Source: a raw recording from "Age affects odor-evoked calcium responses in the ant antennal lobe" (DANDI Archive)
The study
The authors image calcium in the antennal lobe of living clonal raider ants (Ooceraea biroi) to ask whether odour coding differs between young, nurse-like ants (about two weeks) and older, forager-like ants (about two months). Ants receive one of five general odorants, one of two alarm pheromones, or paraffin oil solvent.

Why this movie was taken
It is one of many recordings in that comparison, not chosen for what it shows. A 20-day-old clonal line B worker (ie1-DsRed, ObirOrco-QF2, 15xQUAS-GCaMP6s) gets 48% 3-hexanone, a general odorant, triggered from 2.4 to 7.4 s. GCaMP6s reports calcium in olfactory sensory axons in the glomeruli. Right antennal lobe; up is lateral, right is anterior, though the picture may be rotated or mirrored. Two-photon; 40 volumes, 1.21 s apart, 0-47.18 s; 0.385 µm pixels. Top: mean of 4 planes 25-70 µm deep; bottom: 85-130 µm; glomeruli outside these planes are missed. Left: fluorescence, contrast set per row. Right: dF/F against the first 3 volumes (dark grey none, brighter a rise, black a fall). Planes are aligned in x and y only: depth motion can give flicker or bright and dark mottling, and bleaching slow dimming.

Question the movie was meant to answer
Does fluorescence in the antennal lobe change around the odour stimulus, and if so where, when and for how long?

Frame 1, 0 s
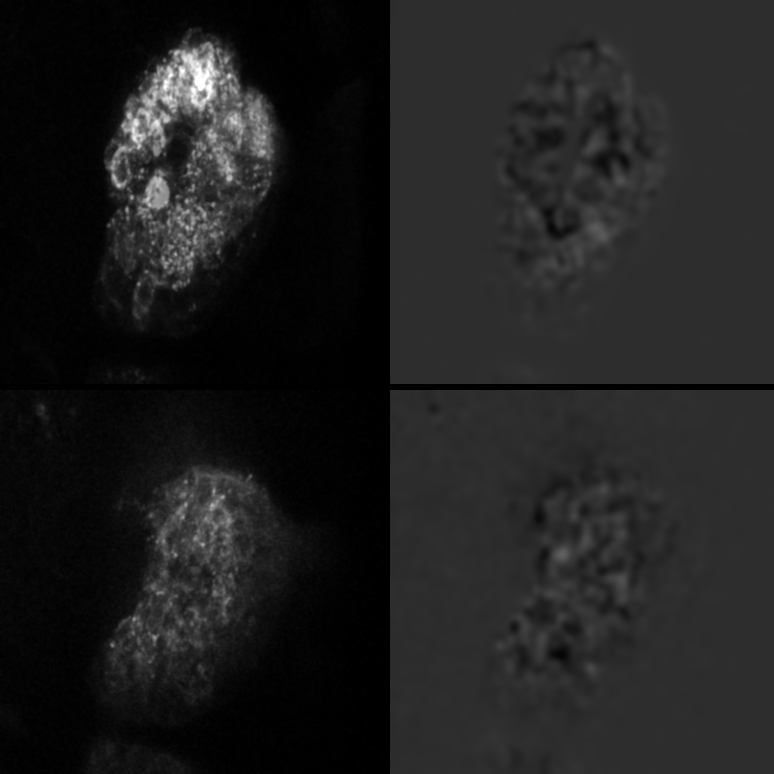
The antennal lobe is at rest, before the odour, with its olfactory sensory axons holding baseline calcium. These axons come from neurons in the antenna that express the co-receptor Orco, which forms a ligand-gated channel together with a tuned odorant receptor (PMC11160473). In insects generally, axons sharing a receptor converge on one glomerulus, where they excite projection neurons and local interneurons; those partners are unlabelled here. Spikes reaching the terminals open calcium channels, so GCaMP6s should brighten in whichever glomeruli 3-hexanone recruits, then fade over seconds as calcium is cleared and the sensor releases it. The test is which glomeruli respond, and for how long.

The superficial planes show axon terminals as dense puncta, some forming rings around dimmer centres, as expected if sensory axons fill the rim of a glomerulus; honeybee sensory axons do stay mainly in the outer region (PMC4148592). One compact body, about 17 by 11 µm, is filled throughout and much smoother than its surroundings. I call it the compact glomerulus, though a bundle of axons could look similar. The dark gap among them probably holds unlabelled fibres or interneuron processes. Deeper terminals form a finer, more even mesh. Resting brightness mixes sensor expression, axon density and calcium, so a bright glomerulus need not be an active one. This volume belongs to its own baseline, and its dF/F is only fine light and dark mottling, most likely noise and slight motion, with no glomerulus-shaped rise.

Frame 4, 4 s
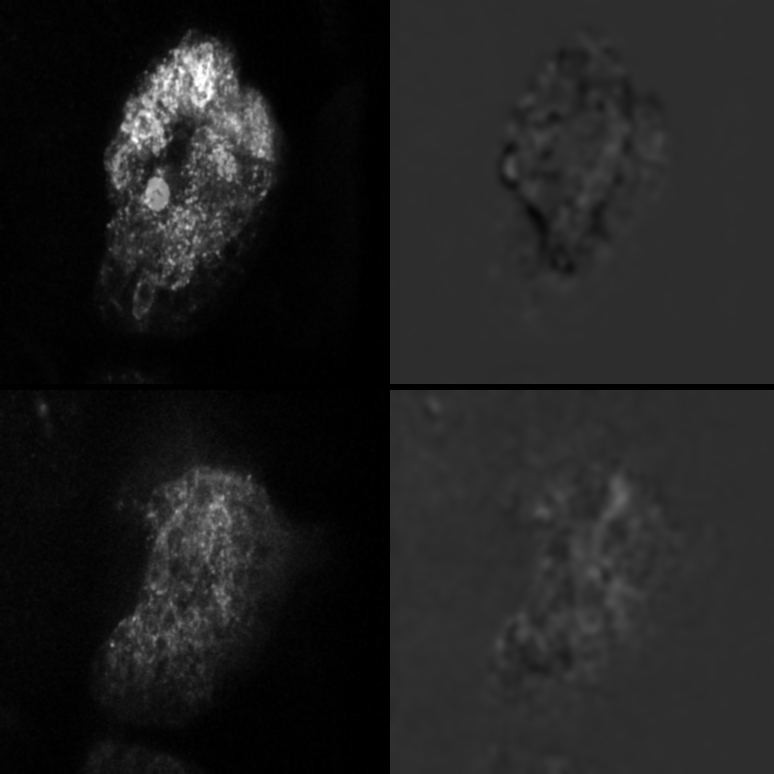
The deep sensory axons may be taking up their first odour-driven calcium, about 1.2 s after the trigger, while the superficial axons show no response. Vapour must travel to the antenna, open enough receptors to make the neurons fire, and let calcium build up at the terminals, so a short lag and a weak start are expected. Deep fluorescence is up about 5%, against a scatter of about 1% in the preceding volumes, and most of this lies in an elongated patch near the edge of the lobe that rises by nearly a third. The compact, filled glomerulus stays flat, so its axons have not been strongly recruited.

The superficial change looks mostly like tissue movement: dF/F shows thin paired light and dark rims along the lobe's edge, and a ring-shaped glomerulus there has lost its crisp outline, as if it slid out of the focal planes. A glomerulus filling with calcium should brighten as a patch.

The deep rise is still small and coincides with that shift, so only persistence or growth would settle it.

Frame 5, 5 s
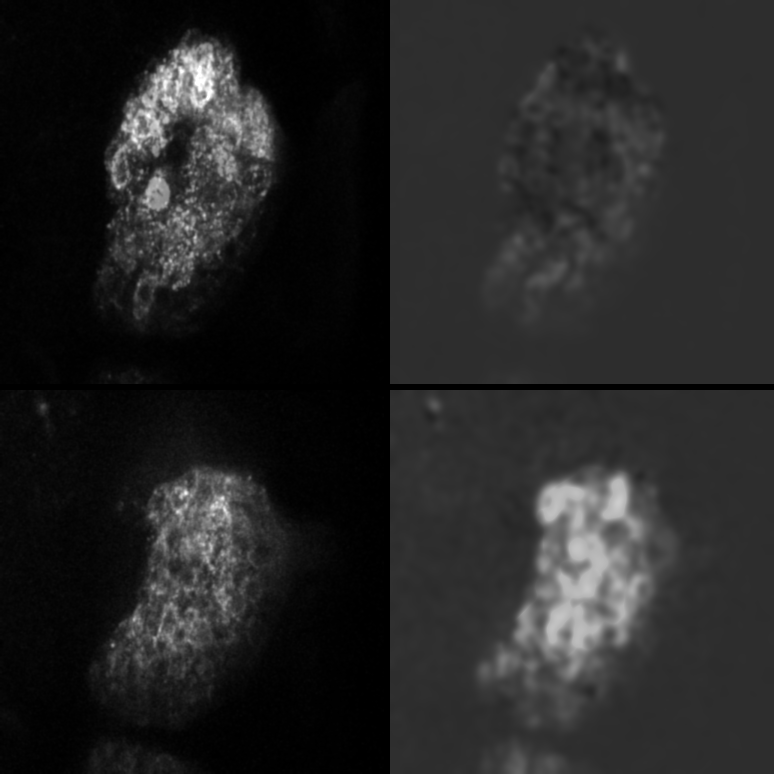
Olfactory sensory axons deep in the lobe now appear to be responding to 3-hexanone, about 2.4 s after the trigger. Within one volume, GCaMP6s rises in many patches, some rounded and about glomerulus-sized, others fused into bands. The elongated rise seen at 4 s has strengthened in place, which supports it as an early response. Many receptor types are probably firing together, as expected if a 48% odour engages even weakly tuned receptors. The patches merge, so I cannot count glomeruli.

The superficial axons stay near baseline: the compact glomerulus is flat, with only faint rises toward one end of the lobe. The input is therefore uneven across depth, not a uniform brightening.

Motion may contribute, because the deep mesh has changed texture and the superficial ring at the lobe's edge has regained its outline. Yet the deep change is almost entirely upward, unlike the earlier paired rims. A decay after odour offset would strengthen the calcium reading.

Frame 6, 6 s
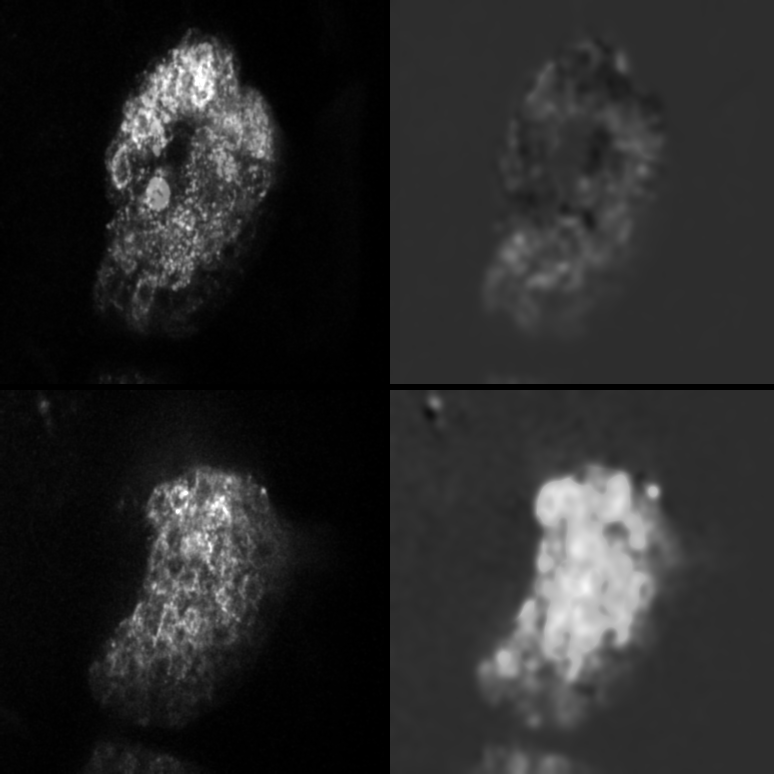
The sensory axons deep in the lobe are still loading calcium about 3.6 s after the trigger, with the odour still scheduled to be on. The patches seen at 5 s have brightened in place and dimmer tissue between them has filled in, so most now merge. Continued firing probably brings calcium in faster than the terminals clear it, while GCaMP6s binding adds lag; weaker or later axons may also be joining. One rounded patch near the edge keeps a dim core, consistent with axons filling a glomerulus's rim.

The growth favours calcium over motion, and raw fluorescence rises too, to nearly 90% above baseline. A new bright spot at the lobe's edge could be movement, since an isolated structure outside the lobe still shows a light-dark pair.

Superficial axons toward the lobe's dimmer end have clearly joined, rising by about a third to a half, but the compact glomerulus and the bright opposite end stay nearly flat. Broad recruitment therefore still spares some inputs.

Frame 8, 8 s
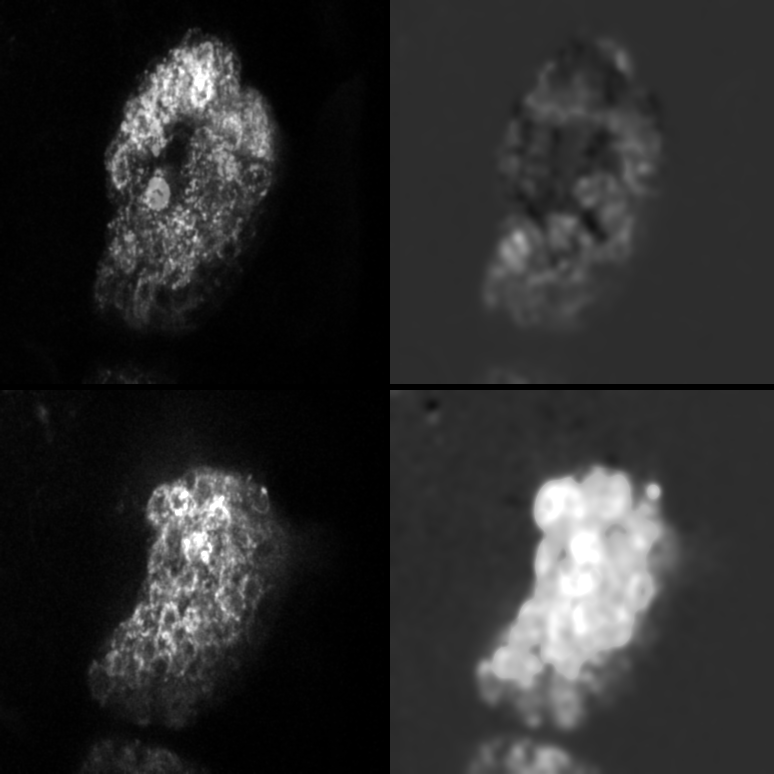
Deep sensory axons keep gaining calcium through the scheduled odour offset, with no decay about 1.1 s later. Vapour may linger in the line or on the antenna, sustaining firing, and GCaMP6s lags behind the calcium it binds, so the peak should trail the valve.

The response is now graded. Several glomerulus-sized patches pull ahead of their neighbours, probably from inputs with better-matched receptors, though resting fluorescence also affects dF/F. Recruitment spreads toward the lobe's dimmer end, where small separate patches have fused, and separate tissue across the dark cleft at that end also brightens. In raw fluorescence, rings stand out from the mesh, as expected if calcium rises in terminals lining glomerular rims.

The isolated structure outside the lobe reverses its light-dark pair, so the tissue shifted, yet the deep rise keeps building. The edge spot has brightened in step with the deep axons, so calcium explains it better than motion. Superficial axons toward the dimmer end now stand 40 to 65% above baseline, well short of the deep rise but a real response, while the opposite end shows only weak change mixed with dark streaks. The compact glomerulus stays unrecruited, dipping by about 5%.

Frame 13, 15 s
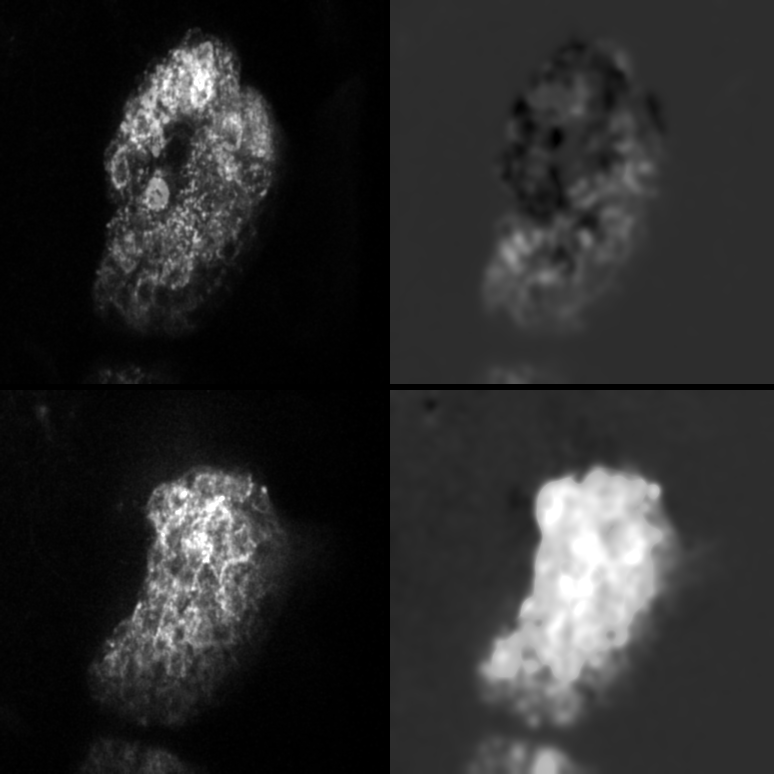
Deep sensory axons reach their calcium peak and begin to pass it, though they are still near 150% above baseline 7 s after scheduled odour offset. The rise finishes spreading by about 11 s, closing most gaps between patches, when it averages about 166%; it then slips by roughly a tenth of that by 15 s. A peak 3.5 s after the valve closes and so slow a fall are slower than GCaMP6s unbinding alone would usually allow, so the neurons are probably still firing, perhaps because concentrated ketone lingers on the antenna or receptors deactivate slowly. In flies, high odour doses prolong sensory firing (PMC4994068). Slow calcium clearance could add to it.

Across the dark cleft, one patch pulls ahead of its neighbours by 10 s and stays bright, so input there is selective.

The size of the early decline is less certain: from about 12 s the deep rings blur into fibrous mesh, suggesting a depth shift.

Superficially, the response at the dimmer end peaks with the deep one, at about 80% near 13 s, while dark mottling grows around the central dark gap. The compact glomerulus falls about 10% below baseline from 12 s. Movement or bleaching could explain this; reduced resting calcium, perhaps through presynaptic inhibition, is possible but untested here.

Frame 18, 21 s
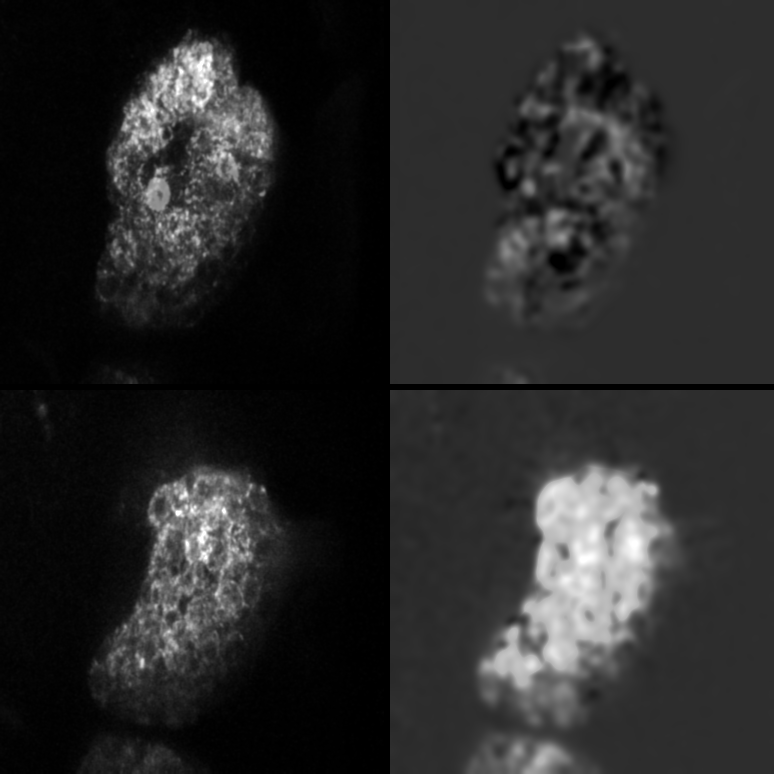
The deep sensory axons are now steadily losing calcium, some 8 to 13 s after scheduled odour offset. Their rise falls from about 140% to 100% of resting fluorescence between 16 and 21 s. From 16 to 18 s the brightest patches dim with the rest while the superficial texture barely changes, so this part is probably real decay: firing wanes as ketone leaves the antenna or receptors adapt, and pumps and exchangers clear the terminals. Recovery is far from complete, since nearly all of the deep lobe remains above baseline. The superficial response at the dimmer end fades over the same seconds, as expected if both share one stimulus.

The next step is less secure. At 19 s small gaps open across the deep rise, mostly toward the lobe's dimmer end, and deep terminals resolve into small rings with dim centres. The superficial mottling sharpens in the same volume and the ring-shaped glomerulus loses its outline, so a depth shift probably made many of these gaps. The selective patch across the dark cleft changes from a filled patch to an arch then too, but keeps its brightness, so it has been displaced more than it has decayed.

The compact glomerulus still shows no rise.

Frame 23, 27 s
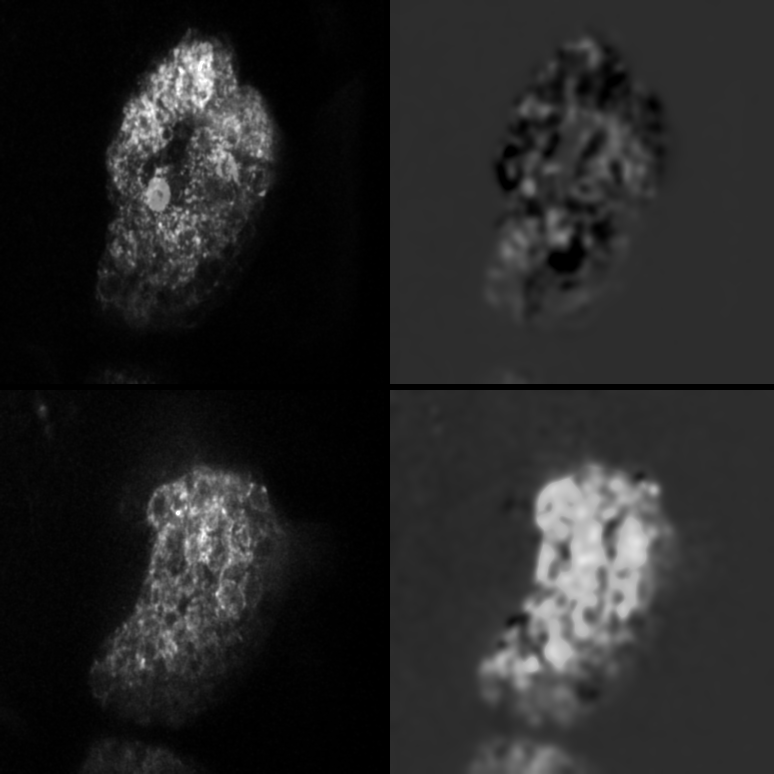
The deep sensory axons keep clearing calcium, slowly and unevenly, about 20 s after scheduled odour offset, and pass half of their peak rise at about 24 s. The lobe shifts back and forth in depth, since superficial mottling sharpens and softens between volumes, and some deep gaps open and close with it, supporting my motion reading at 19 s. Decay still shows when similar positions are compared: at 21, 24 and 27 s the mottling is alike, yet the deep rise dims and its gaps widen each time, and raw fluorescence falls too.

Tissue between the strongest patches drops out first, roughly the reverse of how it filled in. Most of the lobe nevertheless loses the same fraction: at 25 s the stronger three quarters all keep nearly half of their own peak, and only the weakest quarter keeps less, about a third. A shared decline in firing or clearance therefore fits better than each receptor dropping out at its own threshold, with bleaching or displacement erasing the smallest rises early. The rounded patch at the lobe's edge stays high, its dim core showing again, consistent with calcium remaining in rim terminals. The compact superficial glomerulus remains unrecruited.

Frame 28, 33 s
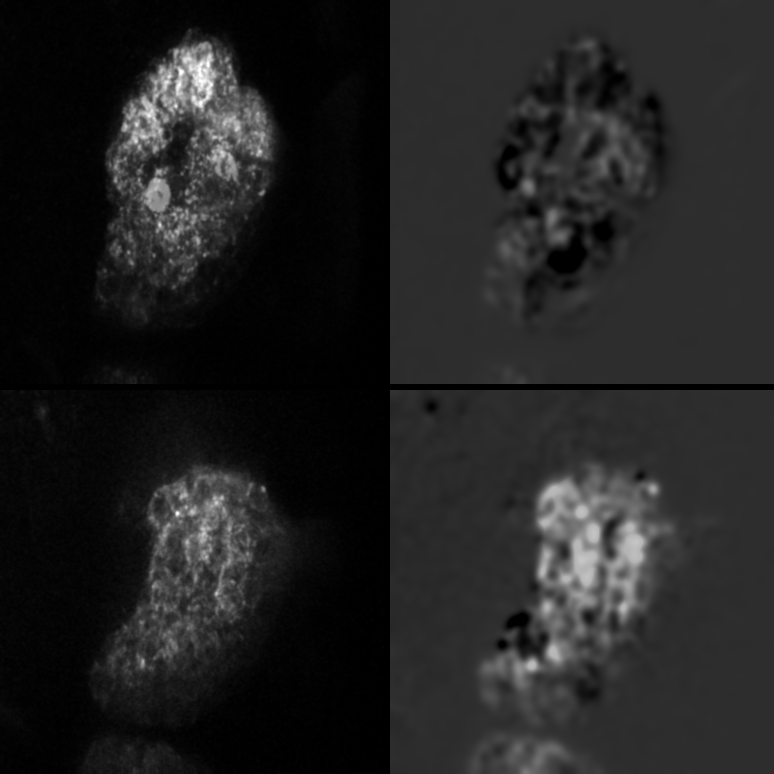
The deep sensory axons are returning toward resting calcium, and by about 25 s after scheduled odour offset only a few small patches stay strongly raised. The lobe alternates between two depths, but the rise dims at each one (27, 29, 31 and 33 s; 28 and 30 s), and raw fluorescence falls too, so this is real decay. The gradual pace suits neurons falling silent as the last ketone leaves the antenna, while terminals pump calcium out. The rounded patch at the lobe's edge has now dimmed clearly, leaving a brighter rim, so even strongly driven inputs are recovering.

Near the lobe's dimmer end, a cluster of terminals drops below baseline. It shrinks at the other depth, so displacement probably causes much of it, unmasked as the calcium rise fades; bleaching or reduced resting calcium could add to it.

The weak superficial rises toward that end also fade at matched depth, suggesting they were partly odour-driven. The compact glomerulus stays unrecruited.

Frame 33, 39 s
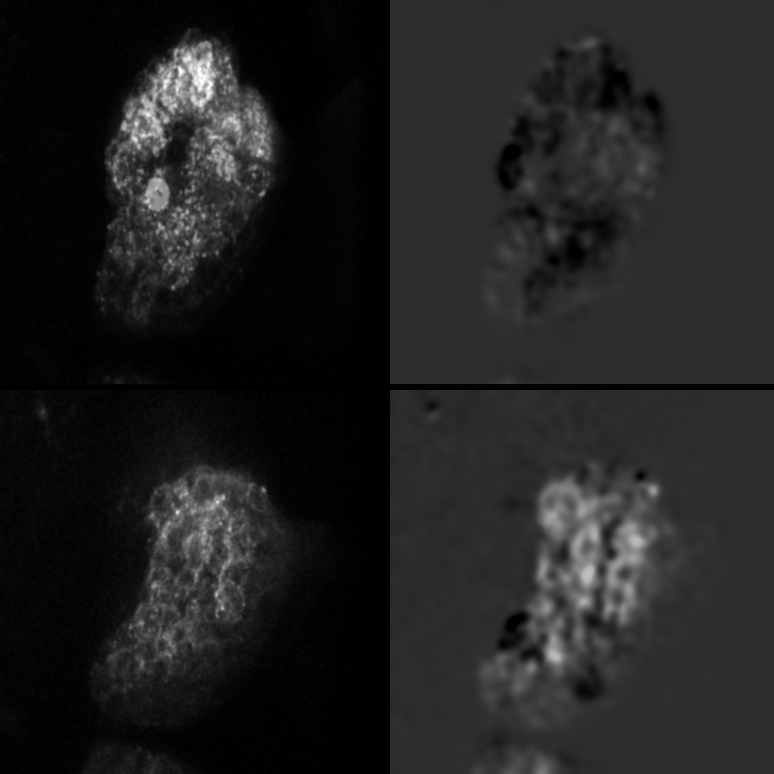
The deep sensory axons are still clearing calcium, but about 32 s after scheduled odour offset they have not reached rest. After a jump between 33 and 34 s the lobe holds steadier, so the decline is easier to trust: the deep rise dims gradually from 34 to 39 s while the superficial texture changes little. Loss this slow suggests a tail of weak firing driven by residual ketone, or slow extrusion from heavily loaded terminals.

As the rise fades, the rounded patch and an elongated neighbour open into rings with dim cores. This fits calcium lingering in terminals that line the glomerular rims, although a lasting depth offset from baseline could sharpen the same pattern and inflate what remains.

The below-baseline cluster persists through this steadier stretch, so a fixed offset or bleaching explains it better than flicker. Superficial axons show only faint rises among dark patches, and the compact glomerulus stays unrecruited.

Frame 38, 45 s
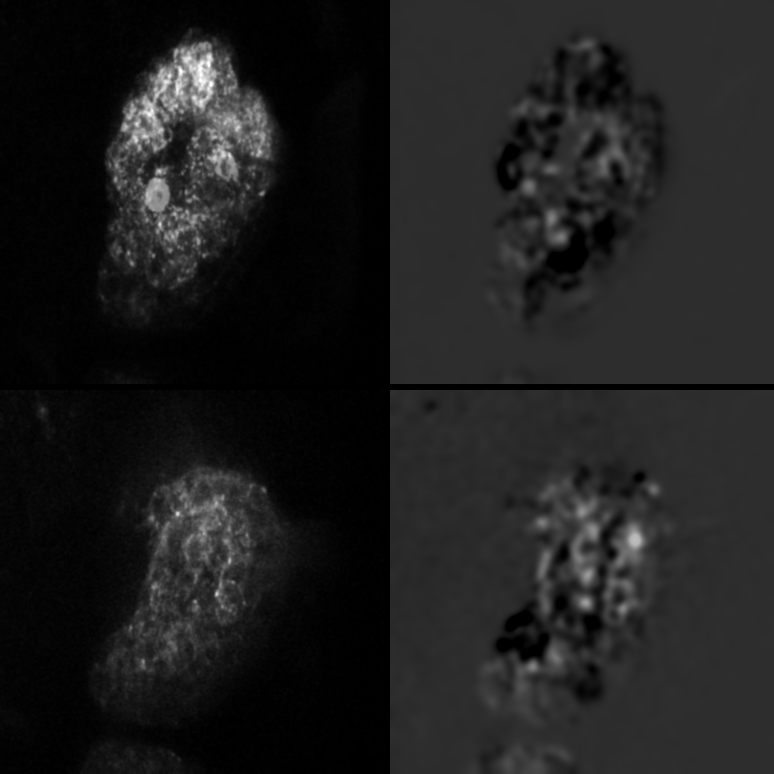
The deep sensory axons are closer to resting calcium about 37 s after scheduled odour offset, and their average rise has nearly gone, though it persists locally. The lobe has resumed moving between two depths, yet the deep rise dims at each one (39, 40 and 44 s; 41, 42 and 45 s), so terminals are probably still clearing calcium as residual firing fades. The tissue across the dark cleft also falls at each depth, so recovery is shared across separate regions. What persists is mostly thin rims and small spots; the rounded patch breaks up at 45 s but looks fuller at 44 s, so displacement shapes it too.

The below-baseline cluster widens at matched depth, as expected if the fading rise unmasks bleaching or slow drift; inhibition of resting calcium remains untested. The bright deep spot that stands out at 45 s is not new: that site joined the first strong rise and has stayed high since, still about 80% above baseline at 44 s. It then steps up to about 150%, so renewed local firing is possible, but the lobe changes depth in the same volume.

Superficial ring-like rises come and go with depth, and the compact glomerulus stays unrecruited.

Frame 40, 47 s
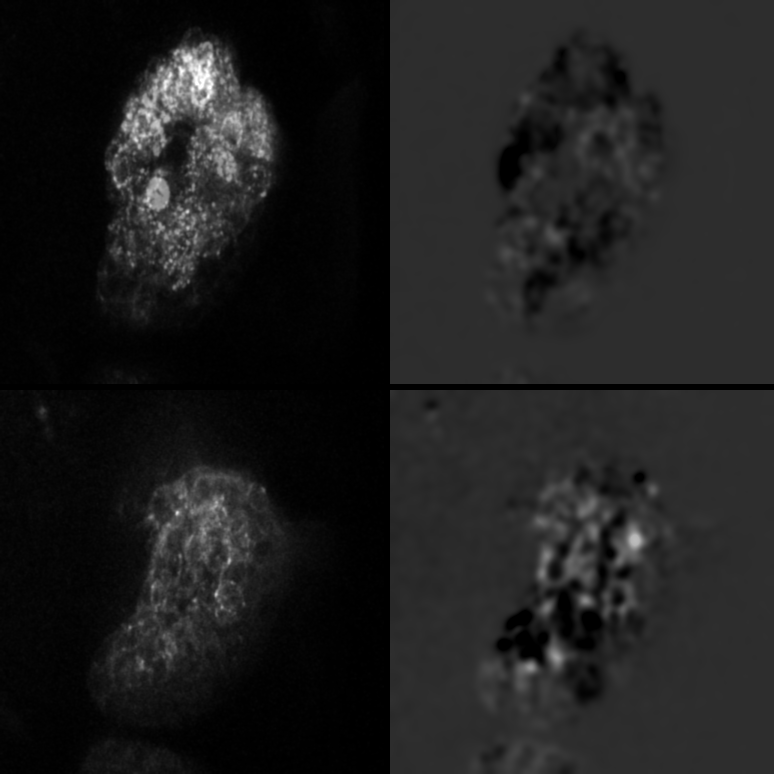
The deep sensory axons finish the recording near resting calcium but unevenly, about 40 s after scheduled odour offset: their average fluorescence is back at baseline, while about a fifth of the tissue remains more than 10% above it and a similar share lies below. The last two steps are mostly displacement: the deep rise looks fuller at 46 s, then thins to rims with wider below-baseline gaps at 47 s, too fast and reversible to be calcium handling alone. The bright deep spot stays well above its surroundings through both volumes despite these shifts; it may be lingering calcium or local firing, though a displaced structure remains possible. Bleaching would pull all these values down, so some residual calcium may be hidden.

Near the compact glomerulus, a strong loss in the superficial planes lightens markedly at 47 s as puncta reappear in raw fluorescence, so displacement explains it better than bleaching or inhibition. The compact glomerulus itself ends as it began, unrecruited.

Overall, 3-hexanone drove broad but depth-biased input: first hinted at 4 s, clear by 5 s, peaking at about 11 s, and half gone by about 24 s, with a long tail probably sustained by residual vapour, slow receptor deactivation or slow clearance.

